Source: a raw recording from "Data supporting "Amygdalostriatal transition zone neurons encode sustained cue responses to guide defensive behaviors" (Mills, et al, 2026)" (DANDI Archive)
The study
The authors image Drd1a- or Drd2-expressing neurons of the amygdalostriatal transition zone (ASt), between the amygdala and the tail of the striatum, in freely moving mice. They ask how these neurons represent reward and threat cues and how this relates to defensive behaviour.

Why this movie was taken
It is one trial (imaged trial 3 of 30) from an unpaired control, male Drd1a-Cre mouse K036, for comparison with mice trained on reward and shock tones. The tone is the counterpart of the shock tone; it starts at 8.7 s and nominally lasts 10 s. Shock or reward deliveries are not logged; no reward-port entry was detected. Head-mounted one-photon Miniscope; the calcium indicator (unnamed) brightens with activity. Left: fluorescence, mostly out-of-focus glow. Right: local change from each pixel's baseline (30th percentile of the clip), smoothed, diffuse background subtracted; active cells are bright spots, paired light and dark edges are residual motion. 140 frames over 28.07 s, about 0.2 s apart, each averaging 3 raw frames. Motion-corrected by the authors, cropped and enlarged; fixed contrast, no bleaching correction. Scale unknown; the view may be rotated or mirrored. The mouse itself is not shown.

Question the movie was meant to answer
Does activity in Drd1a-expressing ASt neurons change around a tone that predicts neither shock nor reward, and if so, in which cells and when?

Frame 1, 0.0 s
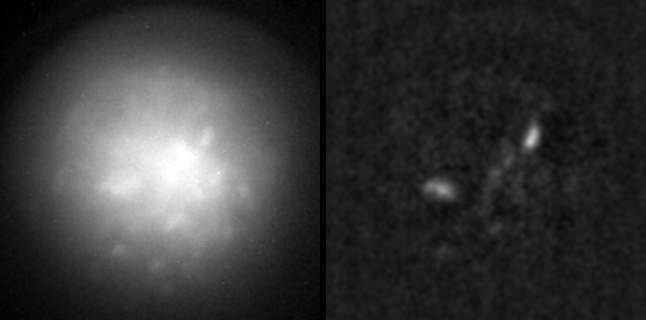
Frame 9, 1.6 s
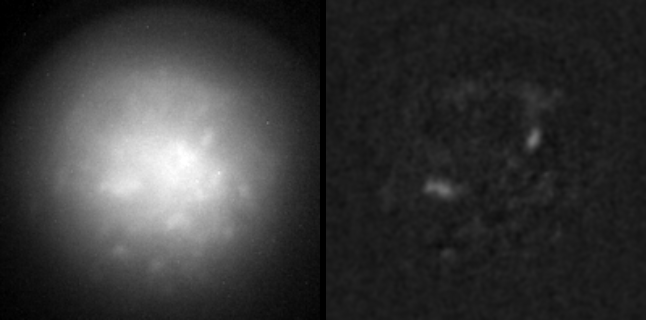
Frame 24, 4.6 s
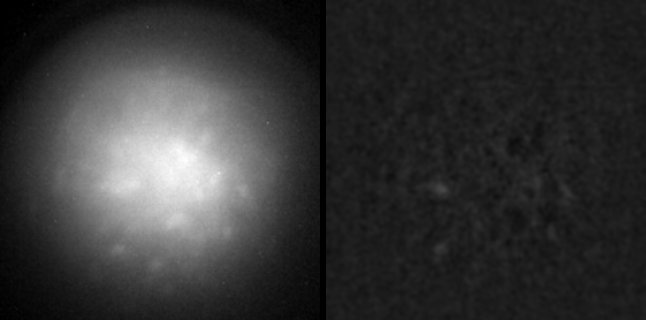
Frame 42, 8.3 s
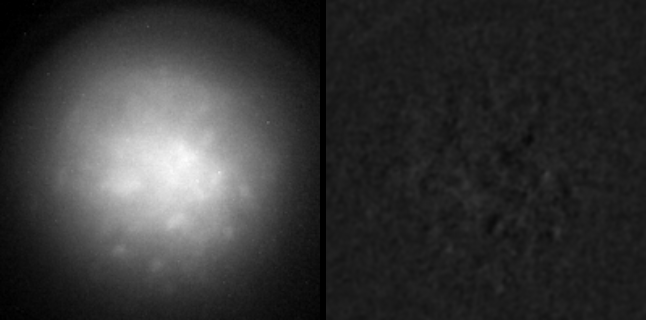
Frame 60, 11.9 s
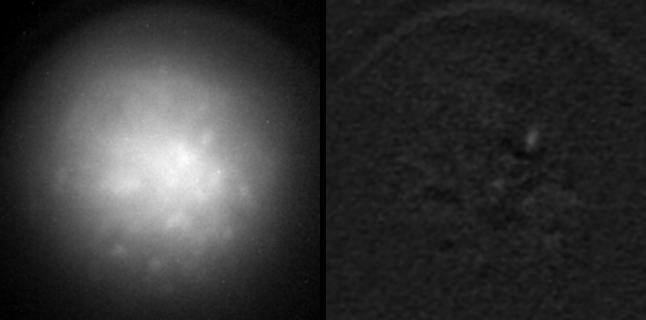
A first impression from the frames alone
The same winding strand lights with both large compact-cell events and fades before the soma each time. Seen: the faint string at 0.0 s and the bright strand at 13.3-13.5 s run along nearly the same oblique path beside the compact cell. At 0.0 s there are no obvious paired motion edges. Both times the strand fades first: it is about half gone by 0.6 s while the cell has hardly dimmed, and mostly gone by 14.1-14.5 s while the cell is still very bright. The field-edge arc is strong at 11.9 and 12.7 s with no strand, so that displacement alone does not produce it. The notes treated the two appearances separately and took the faster fade as evidence against dendrites. Known: thin processes can clear calcium faster than a soma because of their high surface-to-volume ratio, so a faster fade does not exclude them. Inference: this is a fixed structure, either a dendrite or local neuropil coupled to the compact cell, or a gap between vessels through which a brief diffuse glow shows.

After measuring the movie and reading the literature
A short-lived strand flashes beside an active neuron
In one mouse's brain, the same faint forked strand beside a bright neuron glows during both of that cell's large activity bursts on film (one caught only as it faded) and fades about three to four times faster than the cell body, but the film cannot say whether it is that cell's own branch or fibres around it.

What cannot be tested comes first: no other trial of this mouse was supplied, axial movement could be checked only through sharpness, and nothing here resolves single processes. The claim therefore covers one strand in one clip.

Within that limit, the strand is real and is the same object in 2 of 2 large compact-cell events. In frames 67-69 a bent, forked strand lies beside the cell, separated from it. Frames 1-2 show a fainter copy. With shift, stretch, static structure and defocus-like terms removed they still match at 0.64 and 0.54, and none of 120 frames outside the event windows reaches the frame-2 value (maximum 0.18). The ridge is present without background subtraction, so processing did not create it. The match is best in the upper part; the lower-left end and right branch agree less well.

It fades first in 2 of 2: half-decay 0.49 and 0.38 s, against 1.53 and 1.36 s for the soma. Realigned left-panel data give a smaller gap in the first event, 0.72 against 1.28 s.

"Lights" is too strong: onset was seen once, since the first event is already fading as the clip begins. The strand does not follow every event either. It matches weakly in 1 of 4 smaller ones, which are near the noise limit.

Motion is a fair concern, because the image shifts by about one pixel at 13.5 s and nuisance terms explain about half of the pattern variance. Yet shift at 0 s is small, larger shifts elsewhere lack the strand, and sharpness changes in opposite directions in the two events. Strand contrast alone also rises at 19.0 and 24.6 s, so the pattern, not brightness, carries the argument.

The cause is inferred. In the second event strand and soma appear in the same 0.2 s frame, and the strand decays with a lopsided glow, not with the soma. In the first event it decays faster than the glow, which does not fit a single compartment, though that glow includes other sources. Out-of-focus Drd1a processes remain the best reading, about even odds. Vessel gaps fit less well, because resting contrast is 2% and added contrast at least twofold, but haze could hide this.

A similar fast surround passed a fixed rule in 4 of 12 large cell events over 4 movies, in only one of three other mice, so it is not a general property. The nearest paper opened describes striatal neuropil signals around cholinergic somata; faster dendritic decay is also known. Only this local, recurring strand beside a Drd1a cell is new, a new case of a known kind.

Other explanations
1. Dendrite of the compact cell alone, about 18%. For: shared onset (1 of 1 seen), fast decay. Against: broad and bright, no join to soma, shares its decay with the wide glow in the second event, absent in 3 of 4 small events (weak).

2. Diffuse glow patterned by fixed gaps between vessels, about 20%. For: strand and glow share kinetics in the second event; dark wedge beside the strand; raw frame-1 pattern correlates 0.57 with resting structure. Against: resting strand/flank contrast is 2% (1.069 vs 1.049), added light at least 2.1-fold (clipped, so a lower bound) at frame 68; vessel-map fit explains 18-29%; the match survives regression of static structure. At 0 s the raw ratio is only 1.14, so the first appearance excludes it less well. Haze may dilute resting contrast.

3. Residual motion or focal change, about 9%. For: displacement at 13.3-13.9 s with raised body speed; nuisance terms explain about half of pattern variance. Against: little shift at 0 s, larger shifts without the strand, opposite sharpness changes in the two events, match kept after regression.

4. Coincidence of an independently active process, about 3%. With two events it cannot be ruled out statistically.

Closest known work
PMC6338468 (opened), nearest: one-photon microendoscopy of striatal cholinergic interneurons. Same: neuropil signal around somata, rising slightly before them, attributed largely to back-propagating spikes in dendrites. Differs: cholinergic cells, field-wide and slowly decaying. Left as new: a recurring local strand beside one Drd1a cell that decays faster than it.

PMC6974354 (opened): two-photon imaging of cortical layer 5 neurons. Same: calcium rises and decays more slowly in soma than dendrites. Differs: resolved dendrites, other cell type and region.

PMC5871355 (opened): CNMF-E, including dorsal striatum. Same: background from out-of-focus light, neuropil and vessels fluctuating on neuronal timescales. Differs: treated as nuisance, no fixed strand in the passages read.

No paper with this strand pattern in Drd1a amygdalostriatal neurons turned up in 8 searches.

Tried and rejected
- In-plane motion as whole cause: synthetic shifts, gradient regression, far-field realignment; stretch and defocus-like terms added. Axial movement was tested only by sharpness, a proxy.
- Left-panel strand amplitudes: strand pixels clip, 180 and 204 of 459 at frames 67-68; the change panel is preferred. The soma clips in the change panel instead.
- Processing: the change panel uses blur subtraction, 3-frame smoothing and a within-clip baseline. The ridge survives in unsubtracted data against different reference frames. The clip starts about 16 raw frames, roughly 1 s, into the trial if trials are equal in length, so the first event's onset is cut off and start-up dimming may add to its glow.
- Strand/flank ratio after 13.9 s: denominator nears zero.
- Small events as a coupling test: too near noise.
- First automatic surround search: contaminated by neighbours; replaced by a fixed rule with a quiet-time null, which the 24.2 s column narrowly failed (58% left).
- Single-component decomposition: mixed with slow darkening, not used.

